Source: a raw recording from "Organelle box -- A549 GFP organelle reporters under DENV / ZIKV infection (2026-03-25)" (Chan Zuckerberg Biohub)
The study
Live A549 human lung adenocarcinoma cells, each well carrying one GFP-tagged organelle marker, were imaged in 3D every 6 h on a spinning-disk confocal under Dengue virus infection, Zika virus infection or no infection (two control wells). The collection lets organelle markers and cell form be compared between conditions over time.

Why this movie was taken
It is one of 9 fields from the Dengue well (C5) with GFP-tagged G3BP1, a marker for stress granules; nobody chose it for what it shows. Left panel: G3BP1-GFP, maximum projection that may not span the whole cell depth, gamma 0.7, fixed contrast, brightest parts may saturate. Right panel: label-free phase of the same field, one plane. Scale 0.353 µm per pixel. There are only 4 frames, at 0, 6, 12 and 18 h after the first frame; filming began a few hours after virus was added, and the dose is not given. No channel reports which cells are infected. Cells can move, divide or detach unseen between frames. Bleaching, drift and focus were not corrected. Fields of one well may overlap and are not independent replicates.

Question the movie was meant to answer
In a well given Dengue virus, does the distribution or brightness of G3BP1-GFP, or the number and form of the cells, change over 18 h, and if so when and in which cells?

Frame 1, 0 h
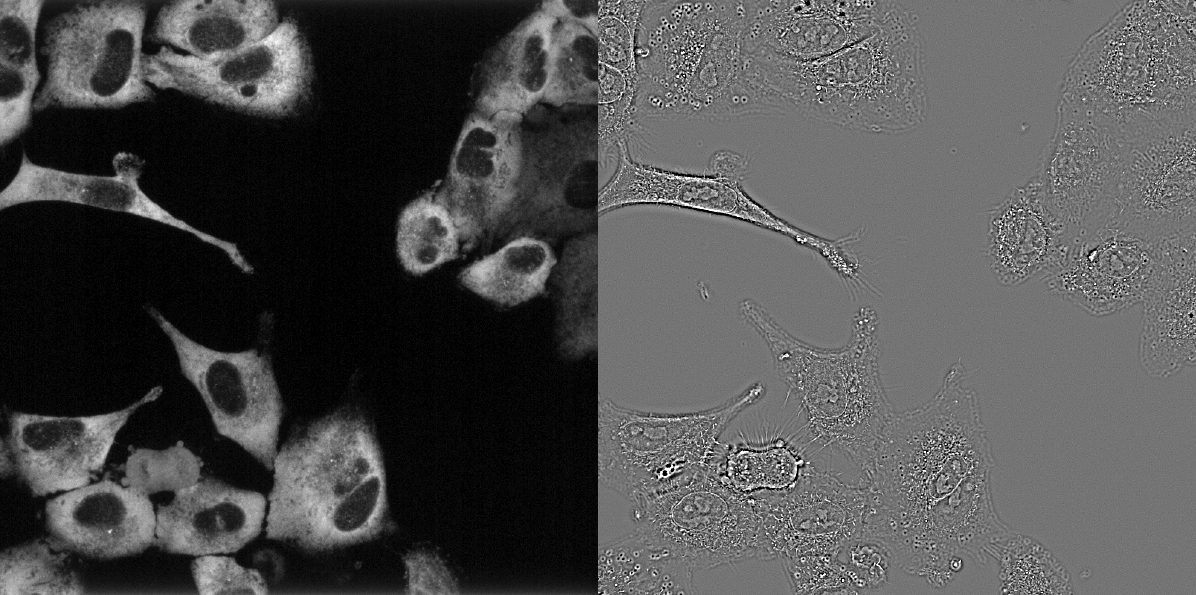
G3BP1 is an RNA-binding protein that normally stays dispersed in the cytoplasm. When stress stalls translation and polysomes release their mRNA, it binds the exposed RNA and condenses with it into stress granules. Dengue virus replicates its RNA on remodelled ER membranes, and in other cell lines it has been reported to suppress stress granules and to bind G3BP1 through its noncoding RNA. The experiment can therefore show either granules forming or G3BP1 staying dispersed, although nothing here marks which cells are infected.

A few hours after virus addition, these A549 cells look unstressed by this measure. G3BP1-GFP fills the cytoplasm almost evenly and is largely excluded from the nuclei. Only rare small specks appear, such as one beside a nucleus in the lower group, too few to call a granule response. Marker level differs between cells, with a much dimmer cell in the right-hand cluster, probably from uneven expression.

The cells are subconfluent, in spread islands with some elongated cells extending thin processes into open space. One rounded, blebbing cell in the lower group is dividing: it is narrowing at the middle, G3BP1 is excluded from two separated zones that are probably the chromosome sets, and retraction fibres still anchor it. Several nuclei in the right-hand cluster are lobed, a variation already present at the start.

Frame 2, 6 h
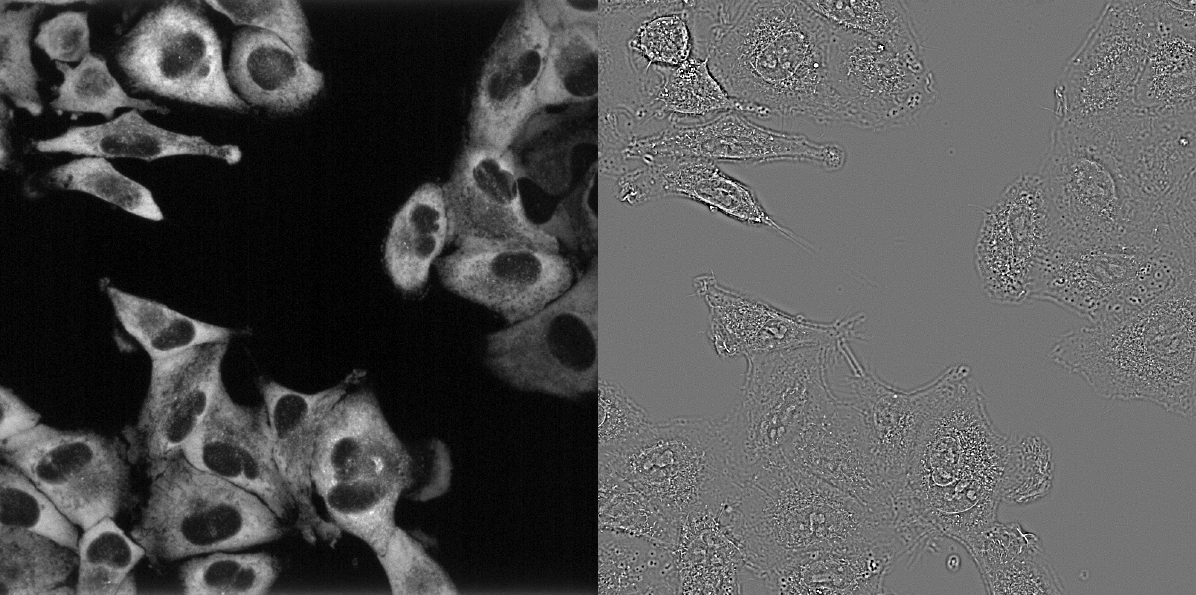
Six hours on, nearly all of these cells still keep G3BP1 dispersed in the cytoplasm and out of the nucleus, so no general stress granule response has begun. That fits either little infection so far or infection without granule assembly, as reported for dengue in other cells.

The exception is a large cell at the right of the lower group. It now holds irregular bright G3BP1 patches beside a dimmer area between its two nuclear lobes or nuclei, plus fine specks in the surrounding cytoplasm. If it is the large cell seen there earlier, its few specks have increased. The patches are less compact than typical stress granules, so G3BP1 may be gathering locally, or cytoplasm may simply be squeezed around crowded organelles.

The cells remain motile and adherent. The lower group has closed up and holds more cells, through division, arrival or both. The dividing cell is no longer rounded there, so it probably finished and respread, though its daughters cannot be identified.

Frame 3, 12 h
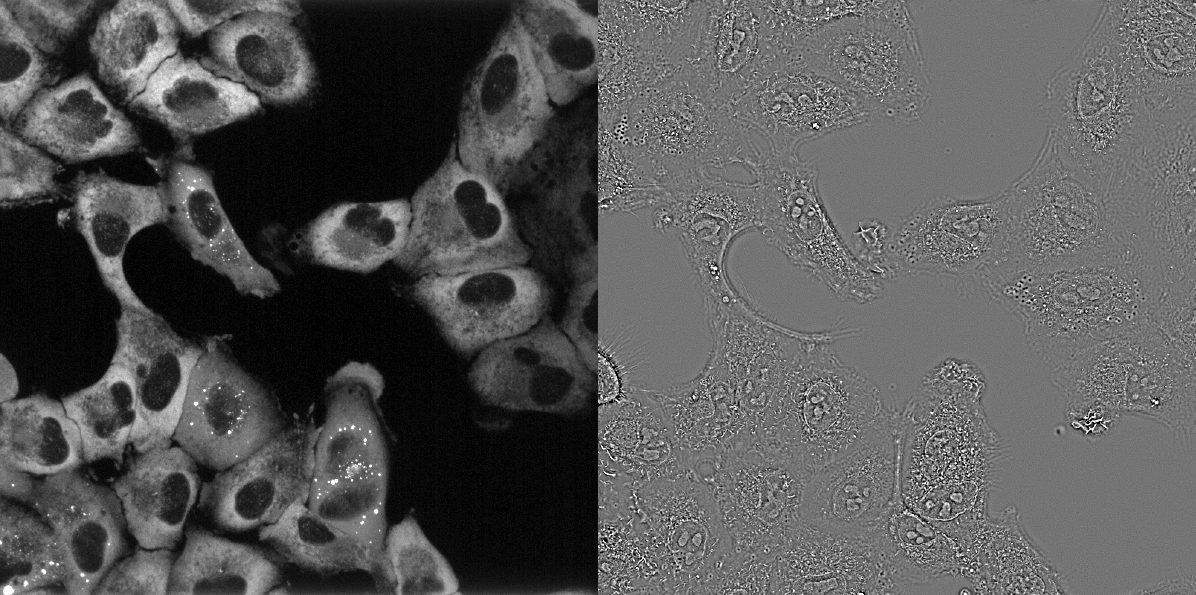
Between 6 and 12 h a minority of cells condense G3BP1 into granules. About five now hold compact, bright puncta, mostly around the nucleus: the elongated cell between the islands and several in the lower group. Most of their G3BP1 still lies outside the granules. The remaining cytoplasm is smoother than in neighbours in the two clearest cells, but it is not consistently dimmer, so these frames do not show the dispersed pool being drained.

Directly touching cells keep G3BP1 dispersed, so the trigger, or the threshold for responding to it, differs cell by cell. Infection is the likely cause, unproven without a viral marker; uninfected control fields at this hour show only isolated specks. Double-stranded RNA could activate PKR, which halts translation through eIF2α. In A549 cells, RNase L activation also gathers G3BP1 into small round bodies (PMC7008361), and dengue often activates RNase L in some infected cells but not others (PMC8177694). This marker cannot separate such bodies from stress granules.

The large cell at the right of the lower group, probably the one with patches at 6 h because it again has two nuclei, now has many granules, some clustered between the nuclei. Those patches were therefore more likely early condensation than crowding. Granule-bearing cells remain spread and attached, so condensation precedes any obvious loss of adhesion.

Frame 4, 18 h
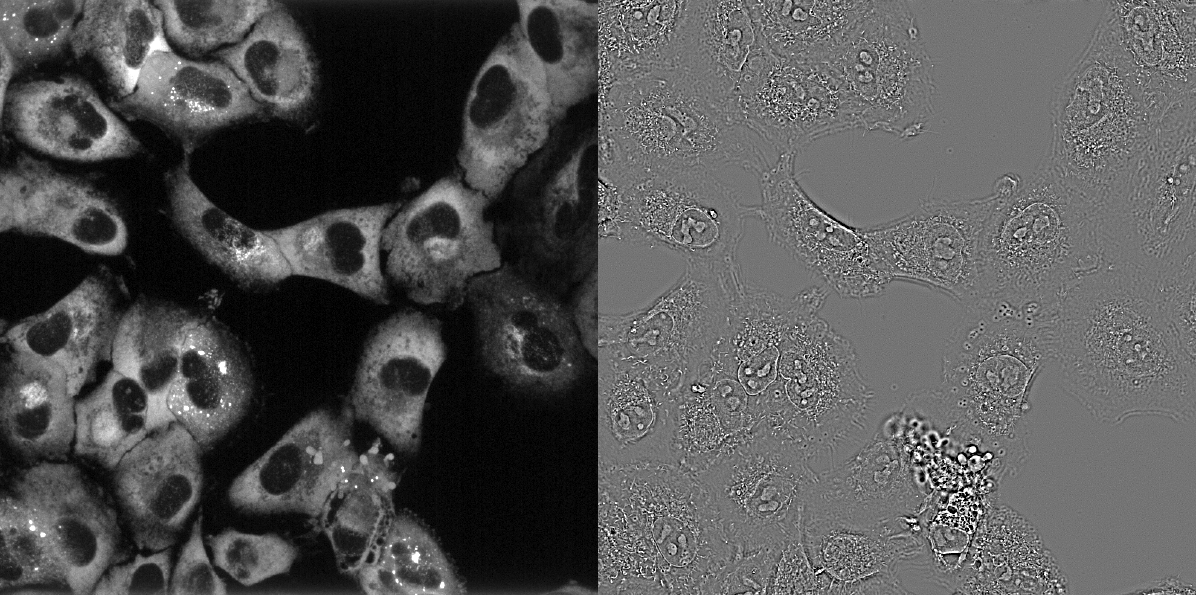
Between 12 and 18 h G3BP1 condensation reaches more cells and changes form, still cell by cell, although strongly bright puncta are no more numerous overall. Two cells in the upper island now carry granules. In the lower group, what is probably the same granule-bearing cell now holds larger, irregular clumps among fine puncta, consistent with granules fusing or growing. The elongated cell has exchanged scattered dots for a juxtanuclear meshwork, and a dim cell in the right-hand cluster has a similar one.

Several other cells gather G3BP1 into a single hazy patch beside the nucleus, without compact granules. The two clearest patches are roughly twice as bright as nearby cytoplasm. In what is probably one of the same cells, this zone was no brighter than the rest of the cytoplasm at 12 h, so G3BP1 probably accumulates there rather than the cell simply being thick. Flaviviruses concentrate ER and viral RNA in such perinuclear compartments (PMC10754076), so G3BP1 may be collecting with viral RNA.

One cell has collapsed into blebs and vacuoles. A nucleus with its outline and nucleoli still excludes G3BP1, so the form of death, apoptotic or vacuolating, is uncertain. A few compact puncta lie among the blebs, so it may have carried granules. It lies where the large granule-rich cell was, but that cell may instead be the granule-bearing cell just below, which has a similar clump between two dark nuclear zones; a small neighbour could then be the one that died. Smooth bright bodies over the adjoining cell match out-of-focus blebs, so they probably lie on top of it. Most granule-bearing cells remain spread, so granules do not mean immediate death.

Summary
G3BP1 stays dispersed in the cytoplasm while mRNA is being translated, and condenses with exposed RNA when translation stalls. At 0 h these A549 cells kept it dispersed, with only rare specks. At 6 h nearly all still did, but one large cell in the lower group held irregular patches and fine specks. By 12 h about five cells carried compact bright granules, mostly around the nucleus, while touching neighbours had none. By 18 h more cells had condensed G3BP1, though bright puncta were no more numerous overall. Some granules had become larger, irregular clumps, two cells held a juxtanuclear meshwork, and others showed only a hazy patch beside the nucleus.

The cells meanwhile moved and closed up, and one was dividing at 0 h. One cell had collapsed into blebs and vacuoles by 18 h, but most granule-bearing cells remained spread. Staggered viral RNA sensing, through PKR or RNase L, would probably explain this cell-by-cell onset, although nothing here shows infection directly.

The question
The movie answers this partly. G3BP1 distribution changes clearly: it is dispersed at 0 h, ambiguous in one cell at 6 h, condensed in a minority by 12 h, and in more cells and more varied forms by 18 h. Strongly bright puncta number about 6, 4, 73 and 70 at the four times. Three fields from two uninfected wells show only isolated specks, without comparable granule arrays or bright juxtanuclear patches. Two other fields of this dengue well also develop granules and patches, one already with a granule-bearing cell at 6 h. The change therefore goes with the dengue well, but one infected well and no infection marker cannot prove that virus drives it in a given cell.

Overall brightness shows no clear trend. The cell-covered area grows from about 42% to 60% by 12 h, then stalls. It also nearly stalls in the other two dengue fields, while it gains 10 to 13 percentage points in the three controls. Slower growth or spreading is possible, but the stall is small, local density differs and these are not independent replicates. Apart from the one collapsed cell at 18 h, no form change clearly follows granules.

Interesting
1. At 18 h, several cells gather G3BP1 beside the nucleus as haze, and two hold a punctate meshwork there. The two clearest patches are roughly twice as bright as nearby cytoplasm, and no comparable patch was seen in controls. G3BP1 may be collecting at viral replication sites: it has been isolated with replication complexes of the related Zika virus (PMC6613768). Confidence is moderate for the accumulation, low for the site. Test: stain double-stranded RNA, NS3 and an ER marker, and examine optical sections.

2. At 12 h, two granule-bearing cells have smoother cytoplasm than neighbours, but granule-bearing cells are not consistently dimmer. Small round bodies could reflect RNase L activity, which dengue triggers in A549 cells (PMC8177694). Confidence is moderate for the texture, low for the mechanism. Test: measure total GFP per cell, image poly(A) RNA and eIF3, and compare PKR- and RNase L-knockout cells.

3. The collapsed cell lies where the large granule-rich cell was and has compact puncta among its blebs. Prolonged condensation might precede death, yet a spread granule-bearing cell just below could be the large cell instead. Confidence is low because identity is uncertain across 6 h. Test: image every 10–15 minutes with caspase and membrane reporters.

